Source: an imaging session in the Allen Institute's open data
# Five somatostatin cells, two of which wait for the picture to go away

Somatostatin (Sst) interneurons are usually described as the cells that strong visual input recruits. In this mouse, two of five did the reverse. They fell silent when a picture appeared and became active in the blank gaps between pictures. One of them burst about half a second before the pupil widened, and a picture on the screen could postpone its response without cancelling it. A third cell seemed to wake up only as the mouse lost interest in its task, but it was mostly following the position of the eye.

Five cells cannot give the proportions of a population, and other labelled cells were visible but not measured. These five do show how differently cells with one genetic label can behave in the same brain at the same moment.

## The circuit and the experiment

Other work has established the outline. Sst cells in the upper layers of cortex pool excitation from surrounding pyramidal cells, through synapses that strengthen with repeated use, and return inhibition to pyramidal dendrites. They receive little direct input from the thalamus, and they respond to acetylcholine and noradrenaline (reviewed by Yavorska and Wehr, 2016). They and the VIP interneurons inhibit each other. In mouse visual cortex Sst cells typically prefer high contrast, whereas VIP cells prefer low contrast and are often suppressed by strong patterns (Millman and colleagues, 2020).

Here, Sst cells carrying the calcium indicator GCaMP6f were imaged about 11 times a second in an adult male mouse. Three lay 280 µm deep in primary visual cortex (V1). I call them the gap cell, the broad cell and the selective cell. One lay at 182 µm in the anterolateral visual area (AL), and one at 268 µm in the anteromedial area (AM). Activity is given as a percentage above each cell's resting brightness.

For an hour, a natural picture flashed for 250 ms every 750 ms, with grey in between. The same picture repeated for a while and then changed to another of the eight in the set. Licking after a change earned water. Occasionally a flash was omitted. This was the mouse's third session with this picture set, after training on a different one. Five minutes of grey came before and after the task, and ten showings of a 30-second film ended the session.

The mouse divided the hour in two. For 29 minutes it worked, catching 70 of 114 changes and often running slowly on its wheel. It then stopped licking for good and sat almost motionless for 31 minutes while the pictures continued. I call these periods working and resting.

## 1. The cells split into two opposite phases

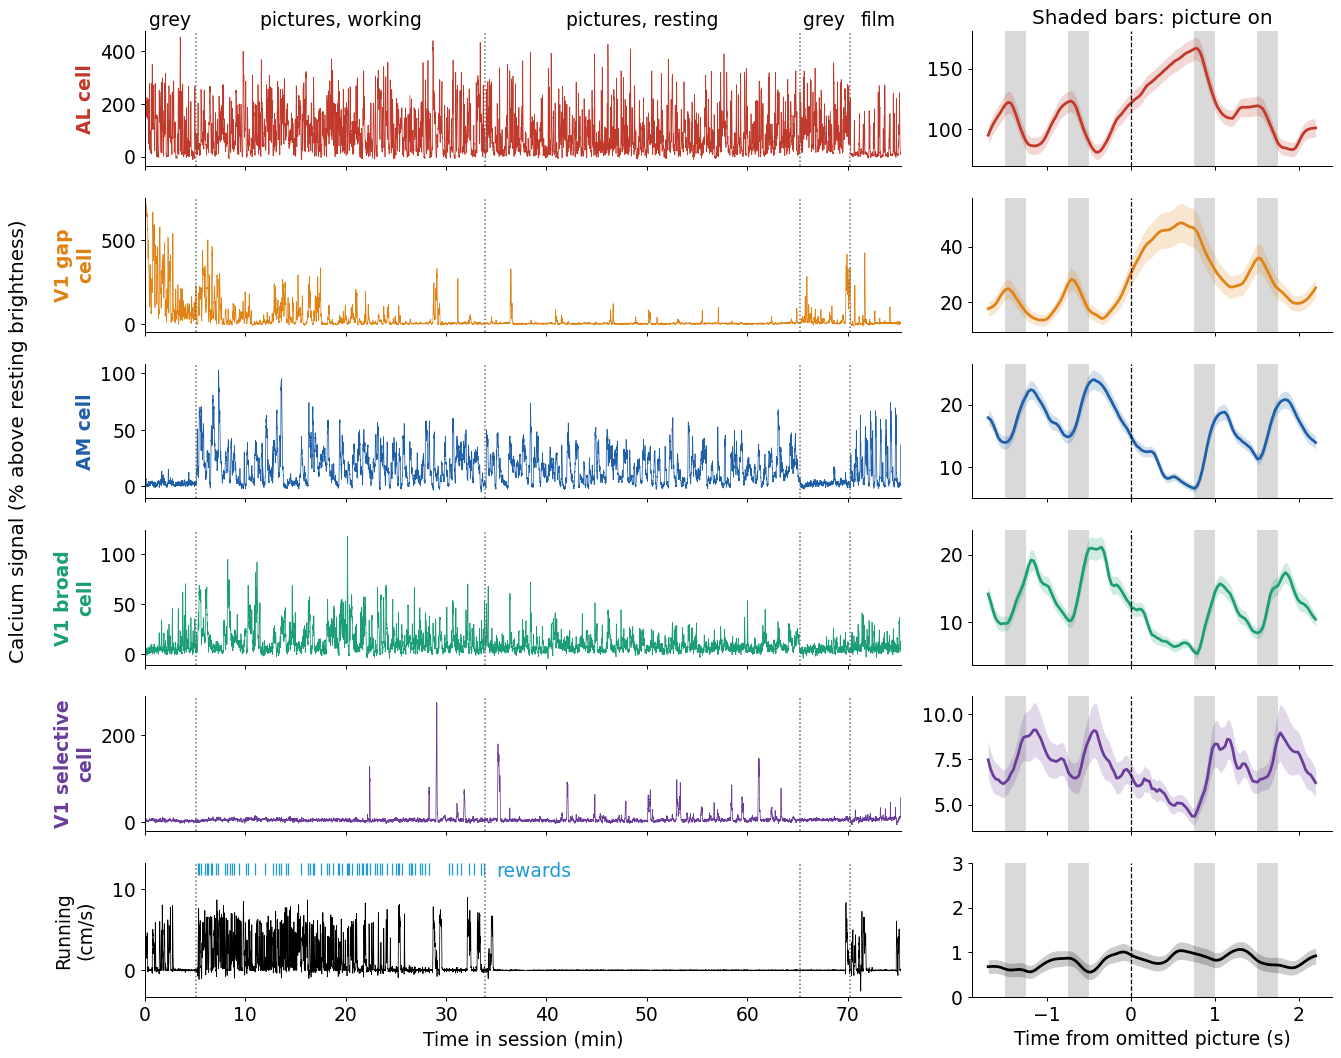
The left column shows each cell through the whole session, and the right shows its average around an omitted picture. The AM cell and the V1 broad and selective cells began to brighten about 0.1 s after a picture appeared and peaked at 0.3 s. The AL cell and the V1 gap cell were brightest just as the picture arrived. They then dimmed, reached a minimum at 0.38 and 0.45 s respectively, and climbed through the rest of the gap.

On an average flash the AL cell lost 32 percentage points and the gap cell 10, while the AM and broad cells each gained 7. All five cells followed the flashes more closely than in any of 500 shuffles of the timing. The signs were the same with or without correction for glow from surrounding tissue. No two cells shared much of their activity (correlations of at most 0.22), so each is a separate source.

The film showed that this was real suppression and more than a late response to the preceding flash. Over its five minutes the AL cell averaged 37% and the gap cell 15%, against about 100% and 44% in the five minutes of grey before it. The drop was sharpest at the start. From the last 20 s of grey to the opening 20 s or so of film, the AL cell fell from 155% to roughly 6% (it was hard to track when so dim) and the gap cell from 237% to 1%. The mouse had just been running, but that does not explain the drop. The gap cell averaged 254% during 20 s of running in front of the grey screen, and only 33% during a minute of running in front of the film. The end of the task produced the opposite switch, with the mouse still. From the last minute of pictures to the first minute of grey, the AM cell fell from 23% to 1% and the gap cell rose from 14% to 43%.

The likely mechanism is that pictures recruit other inhibitory cells, which hold these two down. Upper-layer Sst cells avoid inhibiting one another, so VIP and parvalbumin cells are the better candidates (Yavorska and Wehr, 2016). This recording cannot identify the source, or exclude a withdrawal of excitation.

## 2. A missing picture lets the suppressed cells keep climbing

Across 172 omissions, the AL cell reached 156%, against 100% at the same point in the preceding cycle. The gap cell reached 47%, against 19%. Both effects held during work and rest. The picture-driven cells simply faded, the AM cell from 20% to 8% and the broad cell from 17% to 7%.

Ramping between pictures and through omissions is the published signature of VIP cells viewing familiar pictures in this task (Garrett and colleagues, 2020). Here it appears in cells labelled as Sst, with pictures that were mostly recent acquaintances.

It is tempting to call this a signal of violated expectation, but little here requires one. The rise began in the ordinary gap and continued smoothly past the moment when the picture was due. The AL cell started large bursts at 7.9 per minute during omissions, much as it did on steady grey (7.0 and 8.4 per minute). Its average level late in an omission did exceed its level on steady grey, which was 101–109%, so there may be some rebound. Release from inhibition, with a modest overshoot, is the simplest account.

## 3. The AL cell bursts just before the pupil widens

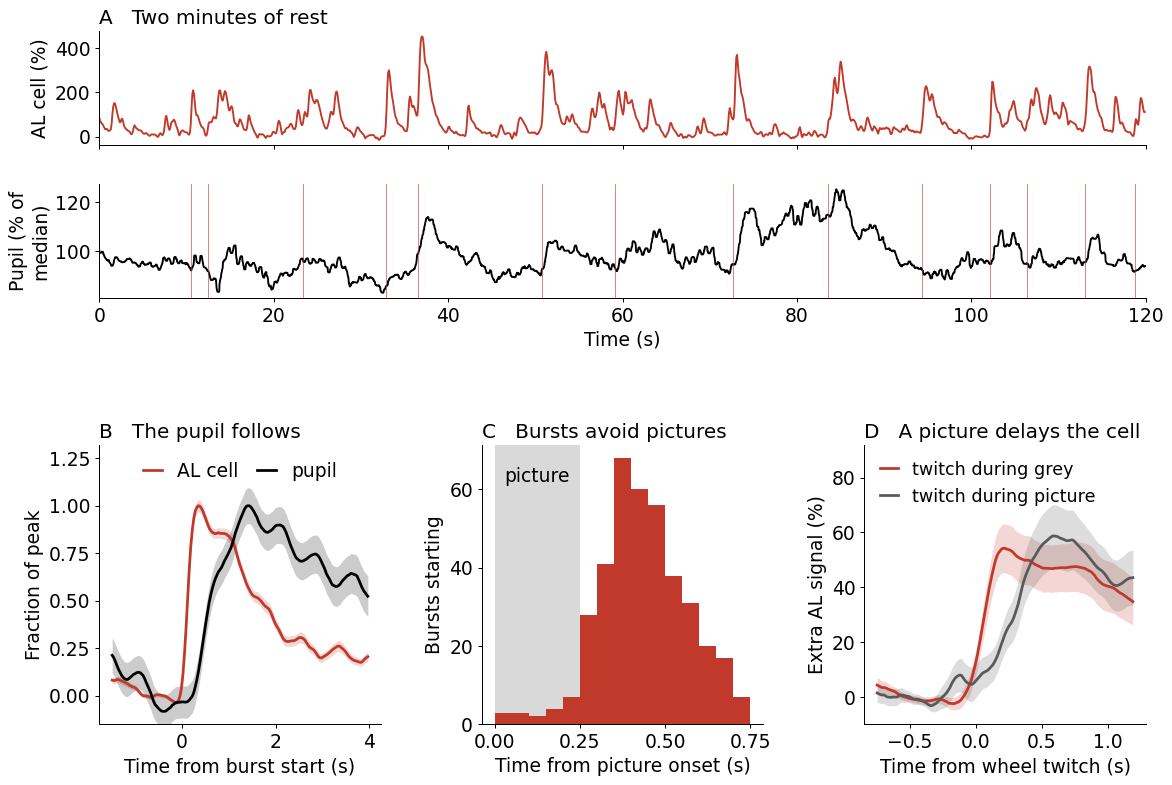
The AL cell's activity came in large bursts, typically rising by about 290 points and lasting 1.4 s at half height. Their rate barely depended on the task: 6.8 per minute during work and 6.6 during rest.

During 30 minutes without running or licking, 89% of 199 bursts were followed by a widening of the pupil, against 46% of randomly shifted moments. Pupil diameter grew by 8% on average, and larger bursts preceded larger dilations (rank correlation 0.59). The cell reached half its peak about 0.5 s before the pupil did (panels A and B; red lines mark burst starts). The iris is slow, so this lead need not mean that the cell acts before arousal itself rises. The relation also held in reverse: 72% of 169 rapid dilations had a burst starting just before them, against 25% by chance.

This one cell predicted 37% of the variance in the pupil's rate of change, in a stretch of rest not used to fit the prediction. It did equally well on the blank screen, where no picture could drive either. The V1 broad cell managed about 10%, and the other three essentially nothing.

The bursts were also tied to movement. A tiny twitch of the wheel accompanied 64% of them, against 34% of random moments. Bursts with no detectable twitch were still followed by a 5% dilation. During work, the cell gained 87 points after picture changes that the mouse licked to, and 68 points around unrewarded licks at unchanged pictures. After the changes ignored during rest it gained only 2. It therefore reports that the animal is stirring, and needs neither a change nor a reward. Displacement of the brain is an unlikely cause, because the bursts were several times the cell's resting brightness and the simultaneously imaged V1 tissue barely moved.

Noradrenergic axons in cortex show similar timing. They track the rate of dilation and lead pupil size by about a second (Reimer and colleagues, 2016). The AL cell's peak also led the pupil's by about a second. Noradrenergic drive is thus a reasonable guess, although cholinergic or motor input could serve as well.

## 4. Vision decides when that internal signal gets through

Pictures occupied a third of each cycle, yet only 19 of 385 bursts (5%) began while one was on the screen (panel C). Burst starts were most common 100–250 ms after the picture vanished.

The mouse's fidgeting did not follow this rhythm. Of 373 wheel twitches during rest, 36% fell within a picture, about what chance predicts. The twitches therefore provide a natural experiment (panel D). After a twitch during grey, the AL cell reached half its response in 0.06 s. After a twitch during a picture it took 0.30 s, a delay of 0.24 s (95% interval 0.14–0.30 s). The eventual response was of similar size, 54 points against 59.

A brief picture thus postponed the response and did not erase it. This suggests an excitatory drive that outlasts a short pulse of visual inhibition, perhaps simply because the fidget itself often went on. It would also explain why flashing pictures moved the bursts in time while hardly changing their number.

Continuous stimulation closed the gate for longer. During the film, 20 of the cell's 21 bursts began between seconds 15 and 26 of the clip. That was roughly the stretch in which the picture-driven AM cell was quietest, averaging about 5% against 22% earlier in the clip. Those scenes probably drive visual cortex weakly. If the AL cell inhibits dendrites as other Sst cells do, it delivers arousal-linked inhibition mainly during lulls in visual input.

## 5. One V1 cell needs the right picture and the right eye position

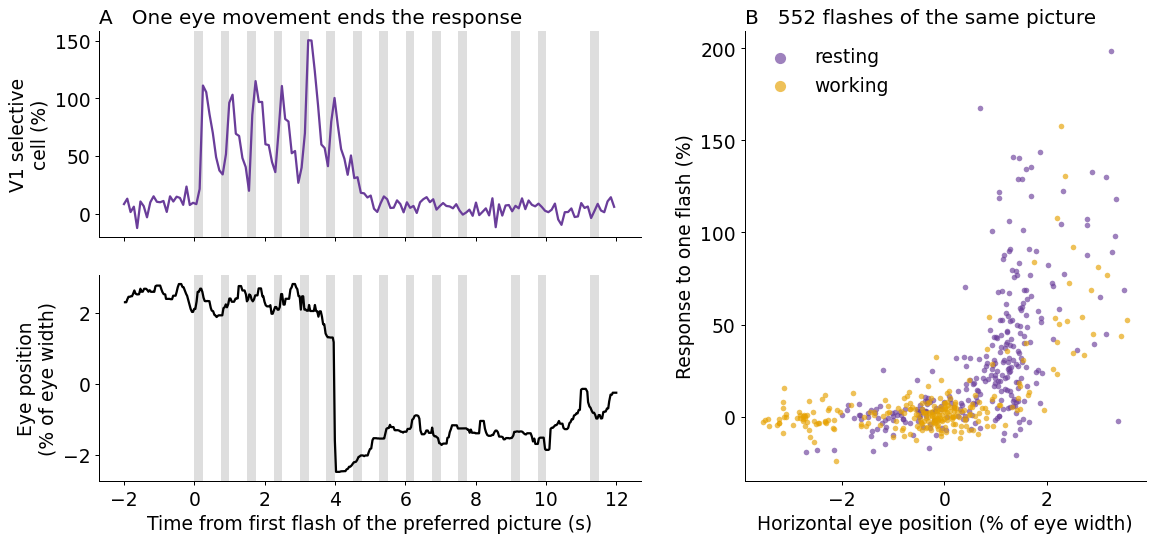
The selective cell responded to one picture, gaining 21 points per flash on average. It gained essentially nothing at the onset of the other seven. Yet for the first 17 minutes of the task it ignored even that picture, through 146 flashes. Overall it responded four times more strongly during rest than during work (30 points against 7). That looks like learning, or like suppression by task engagement.

Eye position probably explains most of it. In the third of flashes with the eye furthest to one side, the cell gave a clear response (more than 20 points) to 1 of 184. In the opposite third it did so to 73% of flashes, averaging 49 points. These two typical positions differed by less than 3% of the eye's width, probably a few degrees of gaze. A single rapid eye movement could switch the cell off from one flash to the next (panel A).

Across 37 separate series of this picture, response and eye position had a rank correlation of 0.85. It remained 0.79 after allowing for pupil size, running and elapsed time. The eye sat in the favourable third for 14% of flashes during work and 50% during rest. At the most favourable positions the cell responded strongly in both periods, by about 60 and 70 points. At intermediate positions it gave only 12 points during work against 36 during rest (panel B), so state, time or a drift in the eye measurement also contributed.

Probably a small feature of that picture slid into and out of the cell's receptive field. Direct modulation by eye position is also possible. Either way, the cell is far more particular than the usual image of an Sst cell summing its whole neighbourhood. The V1 broad cell's response to the same picture varied the opposite way (correlation −0.50), though arousal could account for that. The AM cell responded well to the picture and was indifferent to the same eye movements (correlation 0.00), as a larger receptive field in a higher area would allow.

## 6. Movement recruits three cells, and one builds up over seconds

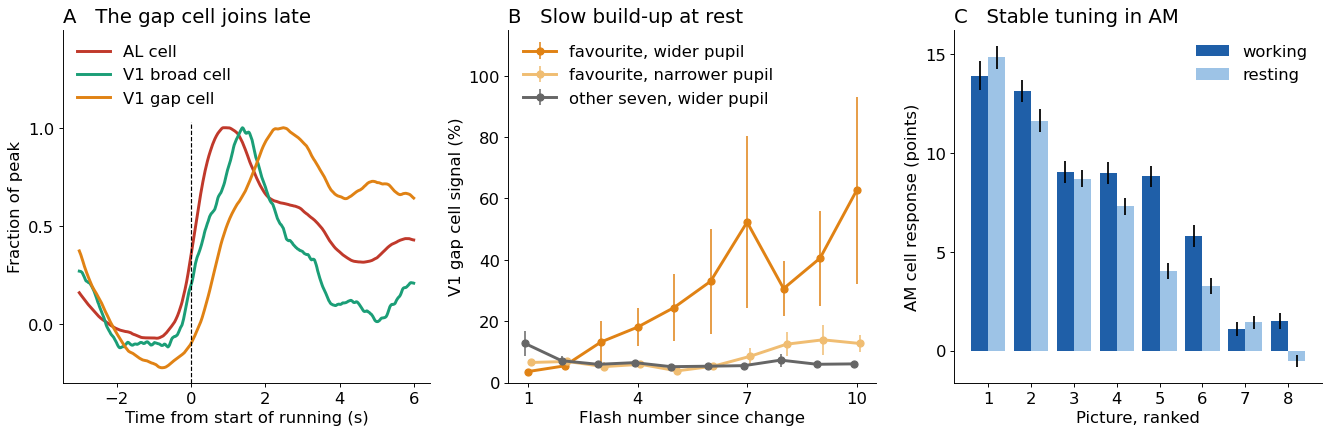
Across 77 starts of running, most within seconds of licking, the AL cell peaked at 0.9 s, the V1 broad cell at about 1.4 s and the V1 gap cell at about 2.5 s (panel A). The first two rose together with the movement, and their order is uncertain. The gap cell was clearly later. The AM cell showed no comparable rise. Running is known to excite most Sst cells when the screen is lit (Dipoppa and colleagues, 2018), but these timings suggest at least a fast route and a slow one.

The broad cell's picture response halved when the mouse stopped working, from 9.4 to 4.6 points. When only still moments with similar pupil size were compared, it was 4.6 in both periods. Movement and arousal are enough to account for the difference, with no detectable effect of the task itself.

The gap cell changed more, from an average of 44% during work to 8% during rest. Within the working period it averaged 70% while the mouse ran and 15% while it stood. Running was not everything, since the cell's level during running also halved as work went on. It had not drifted out of view, because it exceeded 500% when the mouse ran again near the end.

Oddly, this picture-suppressed cell had a favourite picture, the same one in both halves of the task. During rest, repeats of that picture slowly raised its average activity from 6% on the first two flashes to 26% on the seventh to tenth. The rise occurred in 17 of 23 series, but three of them supplied two-thirds of it, and the median reached only 9%. Its size followed arousal (panel B). The cell went from 5% to 47% in the 11 series with the widest pupil, and from 7% to 12% in the remainder. The other pictures gave no such rise, even with a wide pupil.

The cell still dipped at each flash. The same picture apparently supplies both fast inhibition and a drive that accumulates over about five seconds, mainly in an alert animal. Facilitating synapses could do this, as could a gradual weakening of inhibition. The broad cell in the same patch of V1 did the opposite, losing half its response to its preferred pictures by the fifth to seventh flash.

## 7. The AM cell follows the picture, whatever the mouse is doing

The AM cell was the most purely visual of the five. It was nearly silent on grey, at 3%, and its response to the film was highly repeatable (correlation 0.96 between odd and even showings). Its mean flash response fell only from 7.8 to 6.6 points when the mouse gave up. Its preferences, which ranged from 14.5 points for the best picture to 0.5 for the worst, were nearly identical during work and rest (correlation 0.94; panel C).

Its two weakest pictures are of special interest. The AM cell nearly ignored them, giving 0.9 points against 9.2 for the other six. The mouse also detected changes to them less often, 11 of 30 against 59 of 84. As I recall the design of these picture sets, exactly these two were carried over from training and so were long familiar, although the session's own description calls the set distinct from the training pictures.

If so, the cell may inherit a preference for newer pictures from the pyramidal cells that feed it. This is a guess. An ordinary preference for visual features would put those two pictures last once in 28 cases, and I noticed the match after the fact. Nor was it a general rule, since the V1 broad cell responded well to one of the two.

## What the session adds

In this mouse, cells carrying the Sst label were active at two different times: during a picture, and in the pause after it. Those active during the picture ranged from a steady reporter of its identity to a cell that a small eye movement could silence. Those active in the pause combined visual suppression with strong internal drive, fast in one cell and slow in the other. An average over all five would have concealed most of this.

Each area beyond V1 is represented by one cell, so none of these differences can be credited to area or depth. The label is also imperfect. This mouse line marks some fast-spiking interneurons, 6–10% of labelled cells in most of cortex and about 3% in upper V1 (Hu and colleagues, 2013). Whether the two suppressed cells belong to a distinct Sst subtype, or to another class altogether, remains open.

